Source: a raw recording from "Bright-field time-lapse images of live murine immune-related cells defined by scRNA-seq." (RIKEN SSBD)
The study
Single live mouse cells were filmed in bright field, then isolated by an automated cell picker and profiled by single-cell RNA sequencing, which gave each cell its type. One set covers three cell lines; the other, including this movie, covers primary peripheral blood mononuclear cells (CD4+ T, CD8+ T and B cells).

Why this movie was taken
It is one of many recordings pairing a cell's live appearance with its sequenced type; it was not chosen for any event and may be uneventful. It shows one primary CD4+ T cell. No treatment, stimulus or control is recorded; medium, temperature and substrate are unknown. Greyscale transmitted light, Nikon Ti2-E, 20x objective, one focal plane, no fluorescent marker; brightness is optical contrast and depends on focus. 30 frames, 1 min apart, 0 to 29 min. The field is a 32 x 32 µm crop, enlarged 4x (0.08 µm per pixel as shown; original 0.32 µm), with fixed contrast and no frames dropped or averaged. The crop appears to be re-centred on the cell in each frame (inferred), so travel cannot be read from position. Any other cell in view is of unknown type.

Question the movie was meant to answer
What do the shape, outline and internal texture of this cell look like over 29 min, and do they change?

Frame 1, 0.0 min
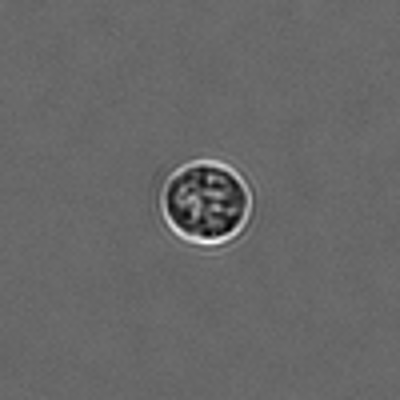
This CD4+ T cell is rounded and unpolarised, with no leading lamella, trailing uropod or bleb along its smooth outline, which is very slightly oval (about 7.4 by 6.9 µm, or 7% longer than wide). At about 7 µm across, it has the size of a small, resting lymphocyte rather than an enlarged, activated blast, although size alone cannot exclude recent stimulation.

In resting mouse T cells generally, a nucleus rich in condensed chromatin fills most of the volume, leaving a thin shell of cytoplasm with a few mitochondria and the centrosome. Cortical actin and myosin, linked to the membrane by ERM proteins that are already active in resting leukocytes (PMC7073024), hold the cell round and support short microvilli too fine to resolve here. Chemokine or antigen-receptor signals can loosen this cortex within minutes, so that the cell polarises, crawls or spreads.

The coarse mottling inside probably combines chromatin clumps with organelles packed around the nucleus, but without a label no patch can be assigned, and focus shapes its contrast. The continuous bright rim suggests an intact, refractile cell, without proving viability.

No stimulus is recorded and no neighbour touches the cell, so the film tests whether it keeps this form unprompted over 29 min, and whether its interior rearranges beneath a steady outline.

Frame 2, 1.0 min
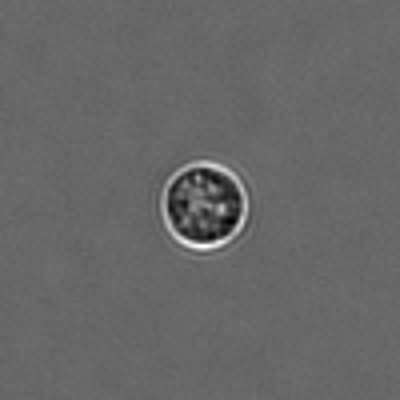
The T cell keeps its round, unpolarised form while the pattern inside it changes almost completely within one minute. The curved and bar-like patches of the first frame have given way to scattered spots, and few can be matched one to one. The outline is, if anything, more evenly circular, which fits a cortex still under uniform tension, with no protrusion or bleb.

The cell has probably also travelled. The faint background texture slides past it by about 7.5 µm, roughly one cell diameter, so the view follows a moving cell. Crawling over that distance would normally need a front and a rear, and neither is visible, so passive carriage or rolling fits better.

Chromatin in interphase nuclei generally shifts by well under a micrometre in a minute, so clumps dispersing and re-forming across the whole cell is unlikely. A sphere this size rolling 7.5 µm without slipping would turn by about 120°, enough to present a different face without changing its outline. Even without travel, thermal motion could turn a free cell by tens of degrees a minute. Organelles moving along microtubules or a small focus shift could add to the change. One interval cannot separate these, and none requires activation.

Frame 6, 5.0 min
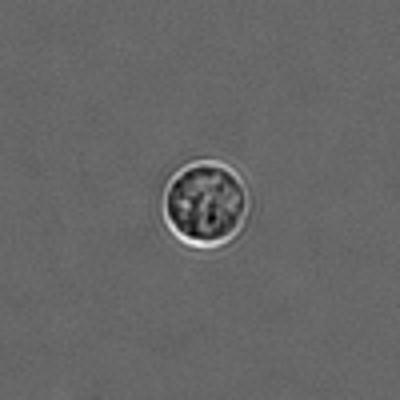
The T cell remains a small, unpolarised lymphocyte, but its interior keeps changing. The mottling differs at every minute and few patches can be followed, so a single roll between the first two frames is not enough. Either the weakly held cell keeps turning, or its organelles and nucleus keep shifting inside it. Mitochondria and vesicles overlapping through the cell's depth could scramble such fine texture with submicrometre moves, and slight focus drift could add to it.

The outline is less fixed than I suggested: it becomes faintly lopsided at 3 min, with one side flattened, is still slightly angular at 4 min, and is nearly circular again by 5 min. No lamella, bleb or uropod forms. Small imbalances in actomyosin tension could deform the cortex and then relax, but a slightly uneven cell turning would look similar. Neither reading implies activation or directed migration.

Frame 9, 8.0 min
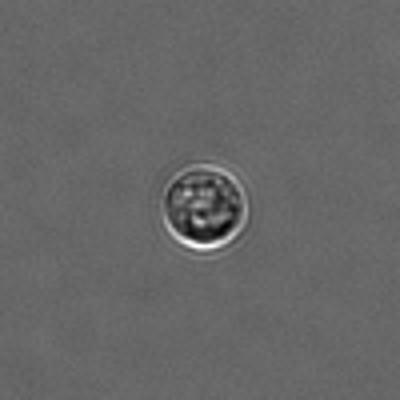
The T cell holds its volume and its rounded, resting form, and for about two minutes it hardly travels. From 5 to 7 min the background texture shifts past it by well under a micrometre a minute, then by about 5 µm from 7 to 8 min, so it probably pauses and is carried on. A brief, weak attachment could do this, as could a lull in whatever carries it. The diameter stays near 7 µm and the outline within a few per cent of a circle, with no bleb or swelling, so nothing suggests loss of osmotic control or cortical failure.

During the pause, part of the interior can be followed for once. The paired dark spots near the centre at 6 min match the small ring-like pattern at 7 min once the cell is turned by about 30° in the plane of view, so the cell or its nucleus probably pivoted in place. The pattern still changed from 5 to 6 min without travel, so rolling along cannot be the only cause. By 8 min, with the cell moving again, broader pale patches have replaced it and nothing matches.

The stronger rim and dark band beneath it stay on the same side from 6 to 8 min while the texture changes, so they are probably optical, from uneven illumination, and should not be read as polarity.

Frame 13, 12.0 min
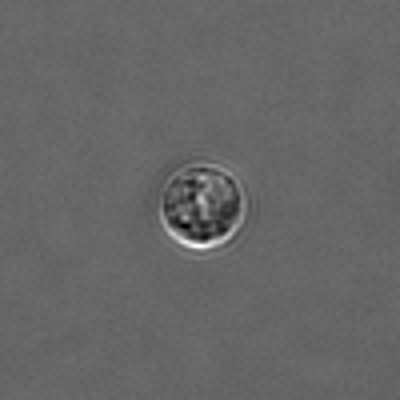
The T cell is slightly oval again and then rounds up, so its outline varies even though the cell stays unpolarised. One flank looks flattened at 9 min, the cell is roughly 6 to 10% longer than wide at 10 and 11 min, little more than in the first frame, and it is closer to circular by 12 min. Both ends stay blunt, with no lamella or uropod, so this is not the start of crawling.

The long axis swings by about 40° between 10 and 11 min while the internal pattern changes. A slightly ovoid cell that turns as a whole would do both at once, so turning fits at least as well as uneven actomyosin tension moving around the cortex. Organelle movement and focus drift can still add to the change in texture, and the thin rim along one side makes the outline there uncertain.

The bright rim and the dark band beneath it weaken at 9 and 10 min but stay on the same side while the contents keep changing. This supports an optical origin from uneven illumination, with a change in height dimming both, rather than a lasting arrangement of the cell's contents.

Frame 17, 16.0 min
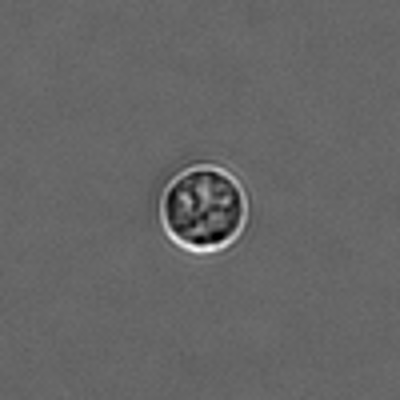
The T cell stays rounded and unpolarised, and the oval shape of 10 and 11 min does not return, so that deformation did not lead to polarisation. A slight flattening along one flank at 14 min is gone by 15 min, and no lamella, bleb or uropod forms. A cortex under nearly even tension would explain the quick return to a circle.

The interior still reshuffles every minute: a branched pale pattern at 13 min breaks into spots at 14 min and becomes broader patches by 16 min. Organelle movement and turning of the cell remain possible.

The rim nearly fades along one side at 13 min, then becomes thick and continuous by 16 min while the diameter stays near 7 µm. The cell's height relative to the focal plane has probably shifted, so this is not evidence of swelling or a thicker cortex. I earlier used a similar rim to play down focus, but over this interval focus probably contributes to the texture changes as well.

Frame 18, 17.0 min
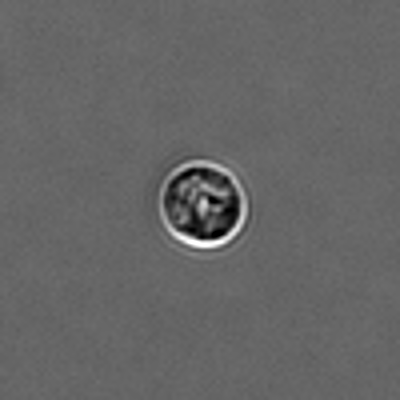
The T cell keeps its size and rounded, unpolarised form while its contents again present a different arrangement. The broad pale patches of 16 min have given way to a compact bright spot near the centre, arched over by thin curved bands, with a dark wedge beside it. The rim stays thick and continuous and the diameter stays near 7 µm, so the focal height has probably changed little. Focus therefore explains this reshuffle less well than the 13 to 16 min changes, leaving organelle movement or turning of the cell or nucleus as likelier causes.

The bands could be elongated mitochondria or the edges of chromatin clumps or nuclear folds, but nothing here identifies them.

The cortex is faintly flattened along two opposite flanks, within the range of its earlier brief deformations. Without a lamella, bleb or uropod, this gives no sign of polarisation.

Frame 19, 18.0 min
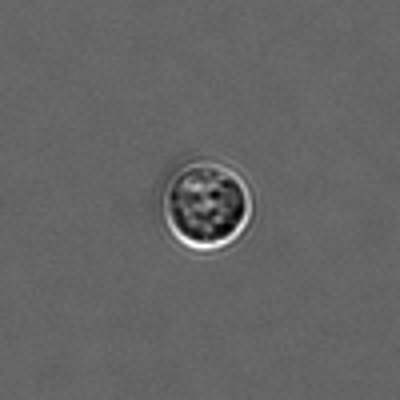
The T cell rounds up again, losing the faint flattening of 17 min, so that deformation also relaxed within a minute without giving rise to a front or uropod. The diameter stays near 7 µm and the outline is smooth, as expected if the cortex is intact and evenly tensioned.

Inside, the central bright spot and the curved bands over it are replaced by scattered pale patches around two small dark spots. The bands therefore cannot be followed as lasting structures, which leaves my suggestion of mitochondria, chromatin edges or nuclear folds untested. Organelles may have moved, or the cell or nucleus may have turned. Because the rim also thins and fades along one side and the internal contrast softens, a change in focal height or a slight tilt probably contributes more here than it did from 16 to 17 min.

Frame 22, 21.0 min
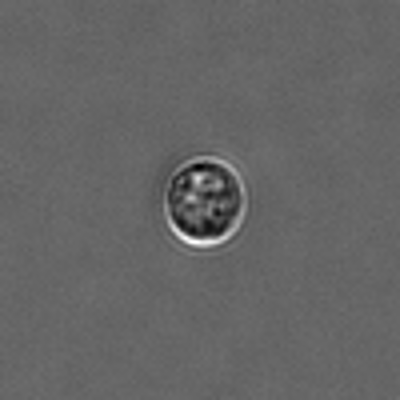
The T cell is slightly oval again at 21 min, so its outline departs repeatedly from a circle without the cell polarising. By then it is about 7.3 by 6.8 µm, or 6 to 7% longer than wide, the same degree as in the very first frame. One flank looks slightly flattened at 19 min and the cell faintly elongated at 20 min, but the rim is so faint along one side there that narrowing or lengthening from 20 to 21 min cannot be measured. The movie therefore does not show whether the cortex squeezed the cell or a slightly ovoid cell turned a longer profile into view. Both ends stay blunt, with no lamella, bleb or uropod.

The interior reshuffles each minute, although a compact dark spot off centre at 20 and 21 min could be one organelle or clump shifting under a micrometre. The rim fades along one side at 19 and 20 min and returns at 21 min, so tilt or focus probably contributes again. The background texture keeps sliding past in the same direction as before, by about 9 µm between 19 and 20 min, so the unpolarised cell is probably still being carried or rolling.

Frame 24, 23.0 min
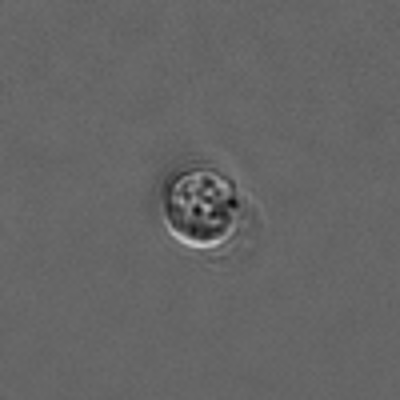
The T cell keeps its rounded form, and the faint curved edge beside it at 23 min is probably a second, weak image of the same cell rather than a protrusion. At 22 min its outline is still closed. By 23 min a weak edge lies about 2 µm beyond one side and fits part of a circle about 6.5 µm across, almost the size of the T cell itself, centred about 3 µm away. A bleb or lamella would have no reason to copy the cell's diameter.

Two other observations favour a double image. The fine grain of the empty background becomes about a fifth weaker in this frame, most on one side of the view, as happens when two exposures are averaged and as no cell could cause. The background also slides by roughly 13 µm between 22 and 23 min, the largest step measured so far, and the faint image is displaced broadly toward the direction of travel. A moving cell caught by two overlapping fields taken at slightly different moments would appear twice; stitched recordings often blend such overlaps (PMC5504007), though none is documented here.

The main body stays about 6.6 to 7 µm across, so nothing shows cytoplasm leaving it. The dark spot just under 1 µm wide lies where the two images meet and need not be a structure. A faint object alongside is not excluded.

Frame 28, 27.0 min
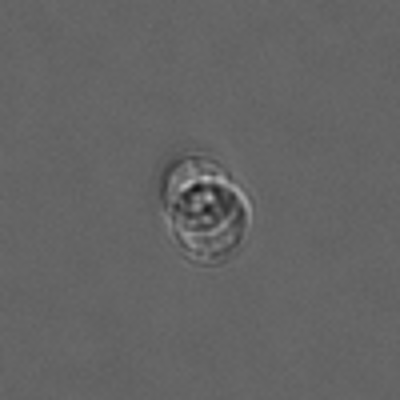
The T cell now appears twice, and the two overlapping round bodies are probably images of the same moving cell rather than two cells in contact. From 24 to 27 min the faint outline closes into a nearly complete circle about 6.6 µm across, matching the T cell, with its own rim and mottling. As it gains contrast the first body loses it, until both are about equally strong at 26 to 27 min. A second cell drifting in would not fade the first.

The fine grain of the empty background weakens in step. Its variance falls from about 70% of the earlier level at 24 min to just over half at 27 min, close to the half expected from two equally weighted exposures. Focus or a neighbouring cell cannot do that. The view has therefore probably entered a zone where two overlapping fields are blended.

The second image lies about 4 µm from the first at 24 min and 2.4 µm at 27 min, always on the side toward which the cell has been travelling. At its usual pace of 6 to 7 µm a minute, such gaps would take some tens of seconds, although imperfect alignment of the fields could contribute.

The dark shared region is where two images add, so it is not a condensed nucleus or a synapse, and the paling elsewhere is not loss of contents. The texture differs between the images, so identity is inferred, and a real second cell is not strictly excluded. Neither image shows a lamella, bleb or uropod.

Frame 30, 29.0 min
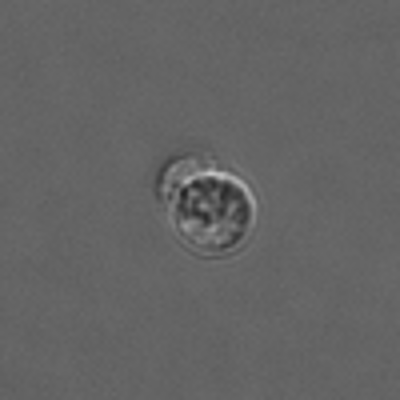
The T cell ends the film rounded and unpolarised, about 6.6 to 7 µm across. The body that now looks full and mottled is probably the newer of its two images, which has become the stronger one. The pale crescent reaching about 2 µm beyond it is what remains of the older image, on the side the cell came from. The apparent recovery from the paling at 26 and 27 min is therefore an exchange between images, not a refilling of the cell or a tilt in depth.

The background grain is still only about half its earlier variance at 28 and 29 min, so these frames remain blended, and the loss of the older image's far edge at 28 and 29 min fits its fading weight. Nothing here needs a bleb, membrane fold or attached cell, although without the full recording a second cell cannot be strictly ruled out.

The background texture slides by about 4 µm and then 6 µm in the last two minutes, in much the same direction as before, so the cell was probably still being carried or rolling. Over 29 min it showed small, reversible changes of outline and constant internal reshuffling, without visible spreading or division. It moved without forming a front or uropod, so nothing shows active crawling. How much of the reshuffling is turning, organelle movement or focus remains unresolved.

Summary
This CD4+ T cell behaves like a resting lymphocyte: its cortex holds it round, about 7 µm across, while its visible contents keep changing. In such cells generally, actin and myosin tension beneath the membrane sets the shape, and a large nucleus leaves only a thin layer of cytoplasm and organelles.

From 0 to 22 min the cell stayed unpolarised. It was slightly oval, by about 6 to 10%, at 0, 10 to 11 and 21 min, and nearer to circular in between. The internal mottling differed at nearly every minute. The background texture slid past the cell at about 6.5 µm a minute in nearly one direction, with a pause at 5 to 7 min, so the cell was probably being carried or rolling.

From 23 min a second round outline of the same size appeared beside the cell and gained contrast as the first lost it; by 29 min only a crescent of the first remained. This is probably one moving cell imaged twice, not a bleb or a neighbour. The T cell showed no visible spreading or division.

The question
The movie answers this partly. The T cell is small and nearly circular with coarse mottling (8 and 17 min), and its outline changes only slightly and reversibly, as the ovals at 0 and 21 min show. Its texture clearly changes: the curved patches at 0 min, the broad patches at 8 min and the central bright spot at 17 min do not match one another. Only from 6 to 7 min, when the cell hardly travelled, did part of the pattern persist, turned by about 30°. One unlabelled focal plane each minute cannot separate turning from organelle movement or focus. Frames from 23 min are probably blends of two exposures, so their outline and texture are weak evidence.

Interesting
1. The interior reshuffles within a minute beneath a steady outline. Rolling and thermal turning of a loose cell could do this, as could organelle transport or focus. Yet in this and three other recordings from the dataset, texture changed as much in minutes without travel as with it, so rolling along is not the whole cause. I am confident of the change, not its cause. Labelled nuclei and mitochondria imaged in 3D every few seconds, with fixed cells as a control, would separate these.

2. The cell travelled at least 130 µm without polarising, judged from the background (measured; passive carriage inferred). A B cell filmed on the same plate moved at a similar speed in the same direction, which favours fluid flow or tilt over chemotaxis. My confidence is moderate. Tracking all cells and inert beads in the uncropped recording would test it.

3. The paired outlines after 23 min are probably a double exposure where two overlapping fields are blended. The background grain fell to about half its variance, as averaging two images predicts, and the two bodies traded contrast. My confidence is fairly high; the blending itself is undocumented. The unstitched fields would settle it. If it is right, these frames give no evidence of a cell doublet in the picked sample.

